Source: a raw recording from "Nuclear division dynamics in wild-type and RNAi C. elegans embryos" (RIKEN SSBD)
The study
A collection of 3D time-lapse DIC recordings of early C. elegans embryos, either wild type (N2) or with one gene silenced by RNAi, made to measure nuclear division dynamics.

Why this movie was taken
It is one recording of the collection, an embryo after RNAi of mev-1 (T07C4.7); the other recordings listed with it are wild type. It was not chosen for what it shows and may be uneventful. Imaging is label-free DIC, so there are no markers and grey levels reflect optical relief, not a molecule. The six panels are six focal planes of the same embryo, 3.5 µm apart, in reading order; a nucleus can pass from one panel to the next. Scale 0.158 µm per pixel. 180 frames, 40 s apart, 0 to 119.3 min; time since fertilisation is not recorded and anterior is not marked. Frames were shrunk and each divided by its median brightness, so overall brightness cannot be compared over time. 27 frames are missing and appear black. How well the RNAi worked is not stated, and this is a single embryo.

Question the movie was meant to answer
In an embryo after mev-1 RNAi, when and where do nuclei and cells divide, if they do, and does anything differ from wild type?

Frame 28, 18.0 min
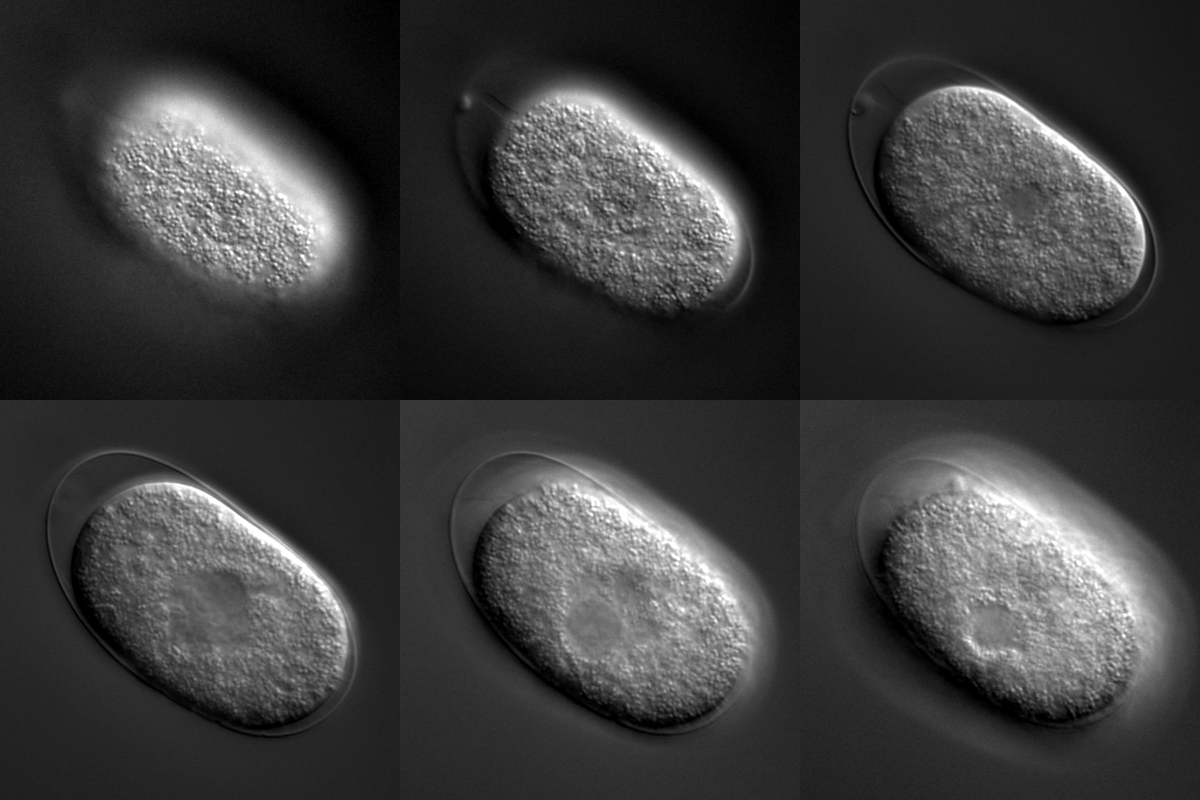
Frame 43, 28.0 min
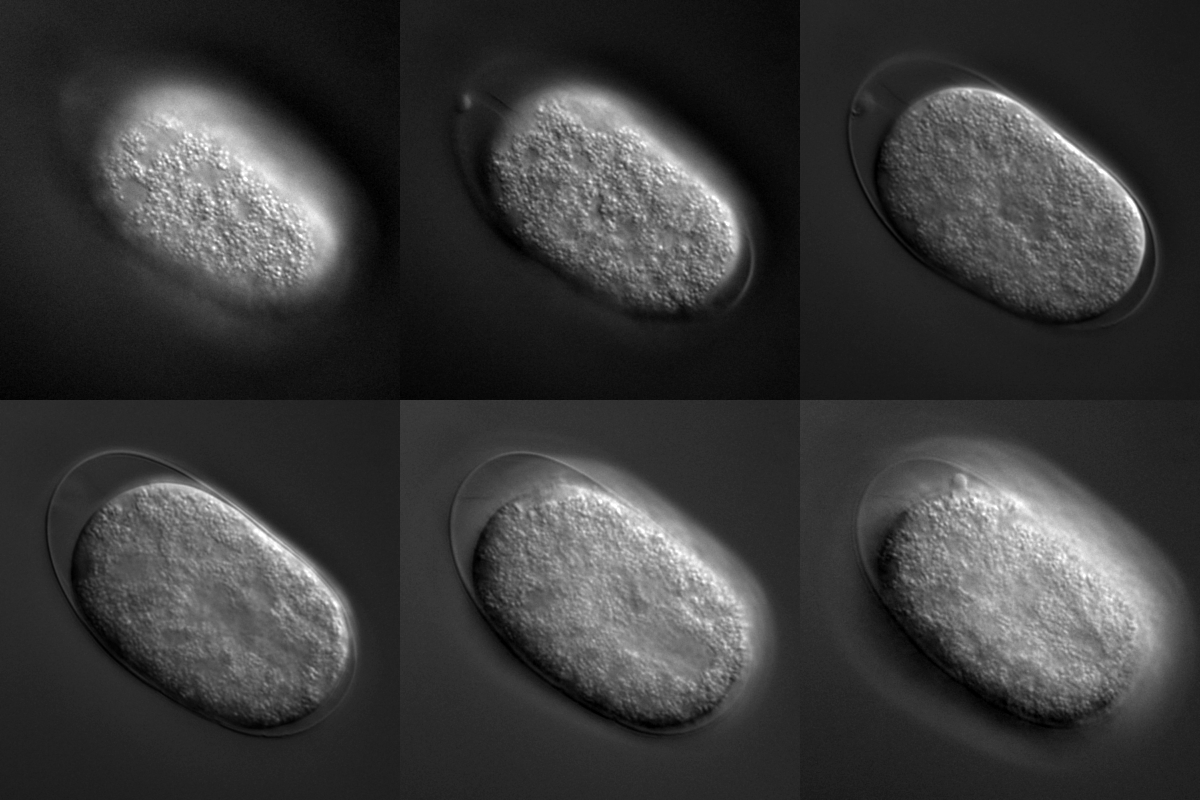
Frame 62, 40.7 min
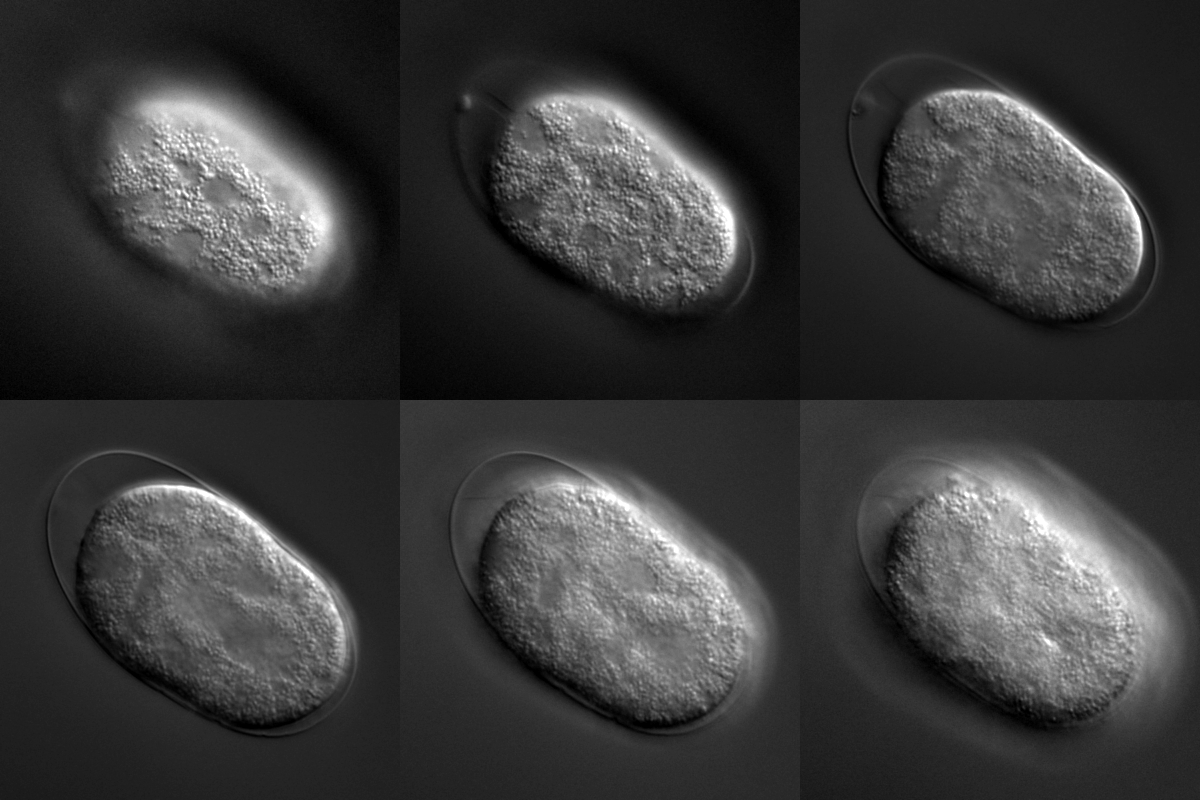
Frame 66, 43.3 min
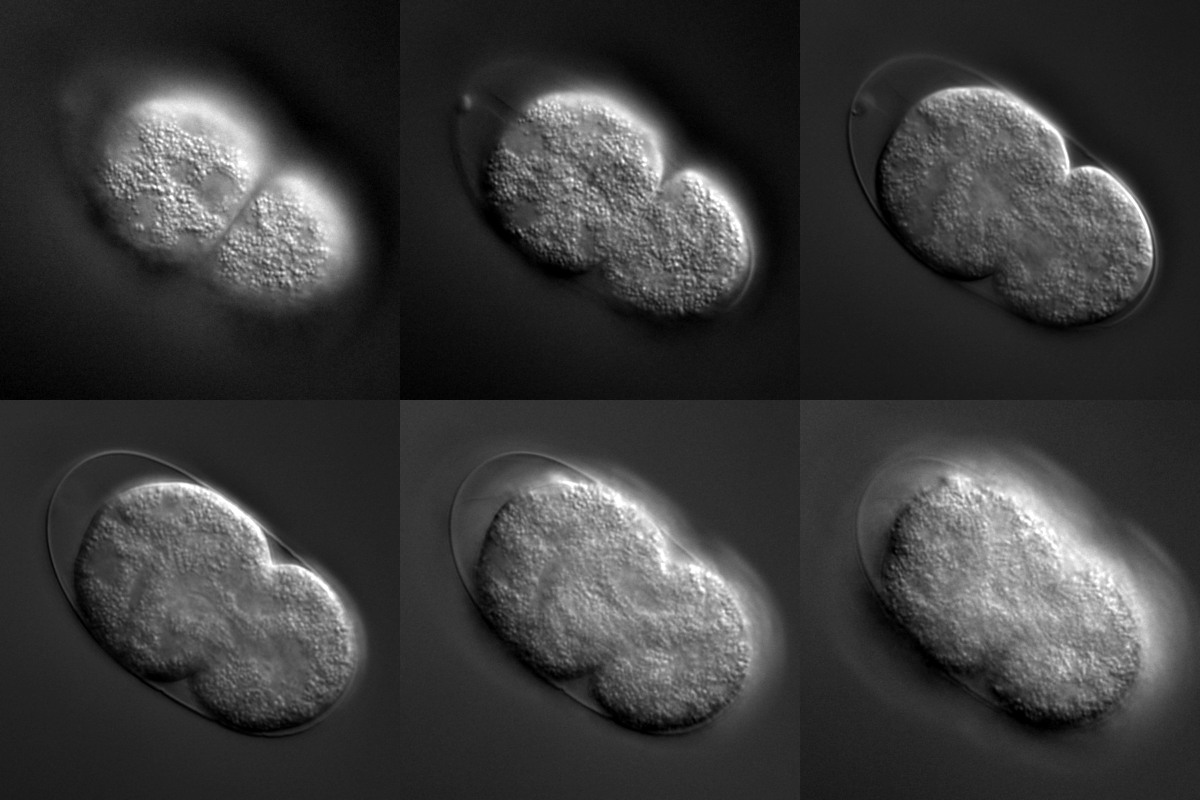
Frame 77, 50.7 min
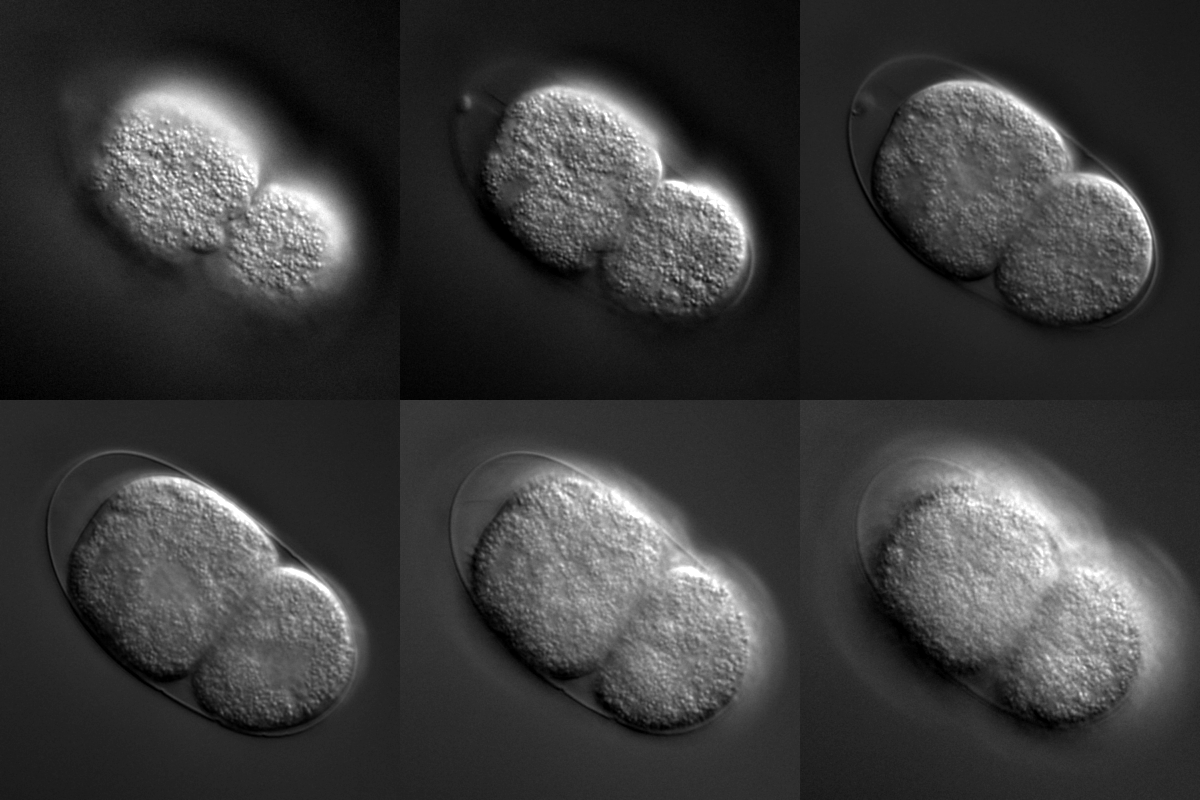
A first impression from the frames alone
Mitosis is stretched several-fold, yet the cleavage that ends it runs at near-normal speed. Frames: pronuclear outlines are lost at about 22-25 min, no furrow exists at 40.7 min, the furrow is deep at 43.3 min and a boundary crosses all planes by about 48 min. Established: wild-type zygotes furrow within a few minutes of envelope breakdown. Inference: uniform slowing by cold or a failing embryo should stretch cytokinesis about as much as mitosis, but here the delay sits before anaphase or mitotic exit and the contractile machinery then works. This suggests a mitotic checkpoint, slow spindle assembly or slow cyclin destruction, then satisfaction or slippage. It bears on whether loss of respiration has a specific sensitive step. Cause is unknown and this is one embryo.

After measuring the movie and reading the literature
First mitosis very slow, but not mitosis alone
In the one worm embryo filmed after silencing mev-1, the first mitosis took roughly seven times as long as in four untreated embryos and the cut that followed about twice as long, but the stage before mitosis was also several-fold too long, so the film does not point to one sensitive step and cannot name the cause.

What cannot be tested comes first. There is one mev-1 RNAi embryo, no same-day control, no measure of knockdown or respiration, and no chromosome marker. Cause and mechanism are untested; the claims below concern this one embryo against four wild types.

The long mitosis is real: 1 of 1 treated embryo, 0 of 4 wild types. The clear pronuclear area breaks up at frames 32-38. The cortex is still smooth at 40.7 min and deeply notched at 42.7 min, with two lost frames between. Breakdown to furrow is 16-22 min; in wild type it is about 2-3.3 min. That is about sevenfold, with extremes of 5 and 11.

The second half needs correcting. The furrow starts quickly, but the outer notch soon stops deepening, and a boundary crosses the mid plane only at 47-49 min. Closure takes 4.6-8 min, against about 2-3.3 min in 4 of 4 wild types: about 2.3-fold, with extremes of 1.4 and 4. It is slowed less than mitosis, though the ranges barely separate.

The inference that the delay sits in one mitotic step is not supported. Pronuclei touch already at frame 1 and stay joined for at least 21 min. In the two wild types that start early enough this takes about 3 min. All three films may begin after meeting, so only a several-fold stretch is shown, not an equal one. A spindle checkpoint acts after mitotic entry (established knowledge) and cannot alone explain it.

By eye the spindle also looks abnormal: after about frame 44 the granule-free space lies in several patches, where wild type shows one two-aster spindle. An automatic patch count did not confirm this. No second cleavage follows, while 4 of 4 wild types cleave again about 15-17 min after the first furrow.

Single-plane viewing and lost frames blur closure by a frame or two, and the median-brightness scaling changes grey levels, not timing. Neither could create a 16-22 min interval. The best account is a severe general slowdown with spindle failure and a cortex that still contracts on mitotic exit (inference, about 0.5).

The nearest paper opened is on cyclin B3 loss: longer prophase and metaphase, then a furrow without chromosome separation. Oxygen removal also holds embryonic nuclei in prophase and metaphase. What is left as new is only the gene, in one embryo. The record reports no timing for it, and searches of the open literature found none. The next test is several mev-1 and control embryos on one mount, with histone and tubulin markers, with and without mdf-1.

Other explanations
1) Spindle checkpoint held by a faulty spindle, then slippage or satisfaction (about 0.2 as the main cause; may also contribute to the best explanation). For: abnormal spindle region, furrow after a long wait; cyb-3(RNAi) does this through the checkpoint. Against: a checkpoint acts after mitotic entry and cannot by itself explain a pre-breakdown stage of at least 21 min. Untested.
2) Slow cyclin/Cdk dynamics, like cyb-3 loss (about 0.15): would slow prophase and metaphase and still allow furrowing. Untested; cannot be read in DIC.
3) Damaged, badly mounted, cold or anoxic embryo unrelated to mev-1 (about 0.15): no same-day control; file names date the wild types to 2003 and this one to 2004. Against pure cold: closure would be expected to stretch by the same factor, and the ranges barely fail to overlap.
4) Missing or spliced frames: neighbouring kept frames show no jump, but continuity across the black gaps 63-64 and 68-69 was not tested and the time axis is taken from the record. Two lost frames are 1.3 min and cannot make a 16-22 min interval.

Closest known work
NEAREST, opened: PMC2991249, cyb-3(RNAi) zygotes. Same: prophase and prometaphase lengthened (there 2-3x), very long metaphase, and the furrow ingresses although chromosomes have not separated; other cell-cycle events go on. Differs: cyclin B3, not a respiratory gene; several embryos, markers, and checkpoint dependence tested. Left as new: only the gene, mev-1, in one embryo.
PMC1343549 (opened in passages): 30 min of anoxia raises metaphase from 20 to 36% of mitotic blastomeres and removes anaphase; with san-1(RNAi) metaphase falls to 1%; mitosis is slower on recovery after 12 h. Same: respiratory block and mitosis. Differs: multicellular embryos, oxygen removal, no zygote furrow timing.
PMC7290841 (opened in passages): treats early C. elegans embryos as spindle-checkpoint competent; no respiration.
PMC11022077 (not opened; abstract): pam-1 mutants, checkpoint-dependent long first mitosis.
PMC12362197 (not opened; abstract): mev-1 mutants have abnormal embryonic apoptosis; the abstract gives no first-division timing.

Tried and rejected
Failed measurements: automatic outline and waist measurement followed the eggshell halo and missed obvious notches, even the pseudocleavage at frame 1, so it neither supports nor refutes anything. First straightened strips used a wrong line in the main movie; redone. The granule-free patch counter gives about 10 patches in wild type as well, so it does not confirm the 'several patches' reading, which rests on visual comparison. Rejected readings: a delay confined to one mitotic step (the pre-breakdown stage is also several-fold long). 'Near-normal' cleavage (central estimate 2.3x; 1.4x at the lowest). Narrowed after the check: 'prophase stretched by the same factor as mitosis' is now only a lower bound.

